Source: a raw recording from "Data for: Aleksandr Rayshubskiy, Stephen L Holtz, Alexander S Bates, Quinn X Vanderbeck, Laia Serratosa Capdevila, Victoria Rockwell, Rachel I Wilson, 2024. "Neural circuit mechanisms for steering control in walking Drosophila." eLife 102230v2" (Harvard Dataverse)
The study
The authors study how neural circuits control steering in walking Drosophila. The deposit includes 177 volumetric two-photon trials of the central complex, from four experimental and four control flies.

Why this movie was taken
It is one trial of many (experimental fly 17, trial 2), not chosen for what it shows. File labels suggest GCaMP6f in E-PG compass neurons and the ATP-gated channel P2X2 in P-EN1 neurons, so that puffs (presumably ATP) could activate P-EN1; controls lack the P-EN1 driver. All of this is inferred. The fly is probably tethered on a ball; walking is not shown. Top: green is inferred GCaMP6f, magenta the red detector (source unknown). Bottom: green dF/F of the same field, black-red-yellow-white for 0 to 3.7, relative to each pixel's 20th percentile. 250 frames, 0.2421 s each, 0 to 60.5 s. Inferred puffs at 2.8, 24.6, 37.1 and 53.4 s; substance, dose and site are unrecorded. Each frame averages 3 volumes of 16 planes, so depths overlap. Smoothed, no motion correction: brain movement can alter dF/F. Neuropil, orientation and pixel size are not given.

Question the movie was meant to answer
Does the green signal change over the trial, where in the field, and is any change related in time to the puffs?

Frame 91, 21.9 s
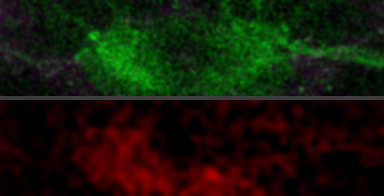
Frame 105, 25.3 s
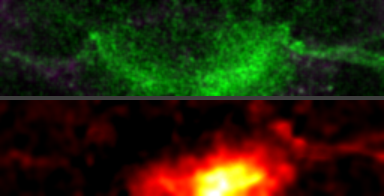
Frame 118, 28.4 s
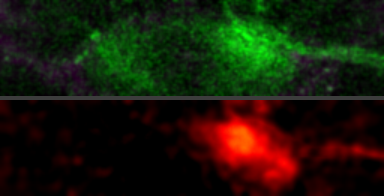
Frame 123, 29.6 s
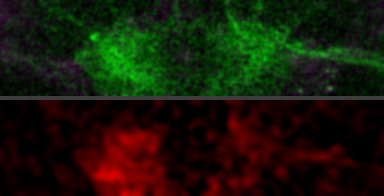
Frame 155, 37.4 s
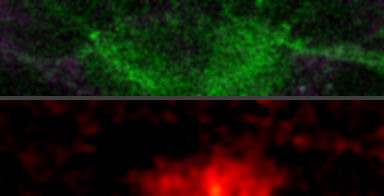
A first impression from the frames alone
Two strong E-PG lobes coexist and swap dominance twice before one survives. Seen: both lower lobes reach the dF/F ceiling by about 26.2 s. The first-flank lobe leads at 26.5 s (mean about 2.5 against 1.7), the lobes are near equal at 26.7 s, the puff-side lobe leads again at 27.0 s, and it is alone by 27.5 s. Established: a compass ring with recurrent excitation and broad inhibition normally supports one bump. Inference: strong P2X2-driven P-EN1 input may briefly exceed the ring's capacity for winner-take-all, so the alternation could expose the competition itself. Alternating left and right P-EN drive, or a fast back-and-forth turn blurred by GCaMP6f decay, could look similar.

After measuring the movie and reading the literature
One wobbling compass bump, not two rivals
After one chemical puff, the fly's compass signal swings across the bottom of the ring and back in about a second; the gap that makes it look like two competing patches is mostly produced by how the colour display treats a dim stretch at the edge of the picture, although one quarter-second frame stays ambiguous.

Two tests that would settle this cannot be run: single-volume imaging with separate depths, and ball rotation. Each frame averages three volumes of 16 planes and the lower arc is cropped, so averaging and cropping could both blur a real split and create a false one.

The E-PG compass normally carries one bump (established). The first reader saw two lobes on the low ring after the second puff, trading the lead, and proposed that strong P-EN1 drive had exposed competition.

The trade of lead is real, in one of four puffs here. The bump rises right of the lower midline, moves to the left flank around frame 110, is back on the right by 112 and continues up that side. Brain motion, repeated frames and saturation do not explain it.

The two separate lobes are largely a product of the display. The lower midline is dim, and the colour panel floors its divisor in dim areas, showing about half the true fractional change there. The gap shown in frame 111 is 49% of peak; without the floor it is at most 12%, and in frames 109, 110, 112 and 113 it is 5% or less. A synthetic single bump at the midline, passed through the measured display ratio, appears as two lobes. The midline has its own activity: it outshines both flanks in 14 of 45 bright frames, including frame 109.

Frame 111 is the exception. Its midline is just below both flanks in two of three bands, by less than one noise unit. Two sources fit that frame better than one, and slightly better in its neighbours, although the deconvolved preference depends on the assumed decay. Flank light also predicts 93% of midline variance, so scatter may fill a true gap. I read it as the blur of a bump moved within the frame, plus fading calcium signal: over the whole sequence one moving bump fits far better than two fixed lobes, though no model fits well, and fly 22 shows a similar plateau in a one-way jump. A very brief double drive is not excluded.

The swing was not seen at full amplitude in twelve puffs from three other P2X2 flies; one is a weaker resemblance. Its cause, a turn or uneven drive from the two bridge sides, is untested.

The nearest paper opened is the source itself: ATP on PEN1 makes the bump jump, and a turn returns it. What remains new is one sub-second swing after one puff. I score it low.

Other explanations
1) Two real bumps competing: about 10%, confined to f111. For: two-source fits and the shallow f111 dip. Against: dip at noise level, f109 brightest at the midline, two-fixed-lobe model much worse. Decisive test, not runnable here: single volumes with resolved planes. 2) Uneven or successive left and right P-EN1 drive moving one bump: possible cause of the swing, roughly as likely as 3; the paper confirms a dye bolus in the centre of the bridge, so both sides may be reached (inference). Not testable. 3) Fast out-and-back turn of the fly: possible cause. Paper puts compensatory turns 1.0-1.5 s after the jump; the swing is 1.5-2.3 s after the puff. Walking not shown. 2 and 3 are compatible with the best explanation. 4) Lobes at different depths: about 10%; planes averaged, not testable. 5) Brain motion: under 3%. 6) Display artefact with no real change: rejected; the centroid moves in unfloored data.

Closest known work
Nearest: PMC12279373 (opened, passages read): same experiment, one bump jumps after ATP on PEN1 and returns. Left as new: only a sub-second out-and-back swing in one puff. PMC9286743 (opened, passages): ring model reproducing Kim et al. 2017; bump slides to near stimuli, jumps to far ones (change at about 90 deg), old bump disappearing. Differs: model, direct stimulation of heading cells. PMC5306390 (opened, passages): model bump locks to one of two competitors and occasionally switches, citing Seelig and Jayaraman 2015. Differs: maintained cues. PMC5440168 (opened, passages): P-EN angular-velocity mechanism; two bumps only in the bridge, one per side. PMC12321575 (opened, word search only): cue shifts, nothing on two bumps returned. Green et al. 2017, 2019 and Kim et al. 2017 were not found or not opened (a check and searches).

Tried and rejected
Motion, duplicate frames and saturation as causes. Deconvolution at four decay values with one- against two-bump fits: two-bump preference also appears in f106 and f108, which have one clear peak, because the extra bump fits the tail (near -15 to 10 deg); not taken as evidence of competition. It also favoured two bumps in f111 at decay 0.35 and 0.45 (BIC difference 5.6 and 6.3) but not clearly at 0.55 (0.2), so that result depends on the assumed decay. Sweep fit in a check did worse than stepwise, probably a local minimum. Flank anticorrelation not used: a moving bump also produces it. Bimodal counts from fly19, fly22, fly23 discarded (masked midline).

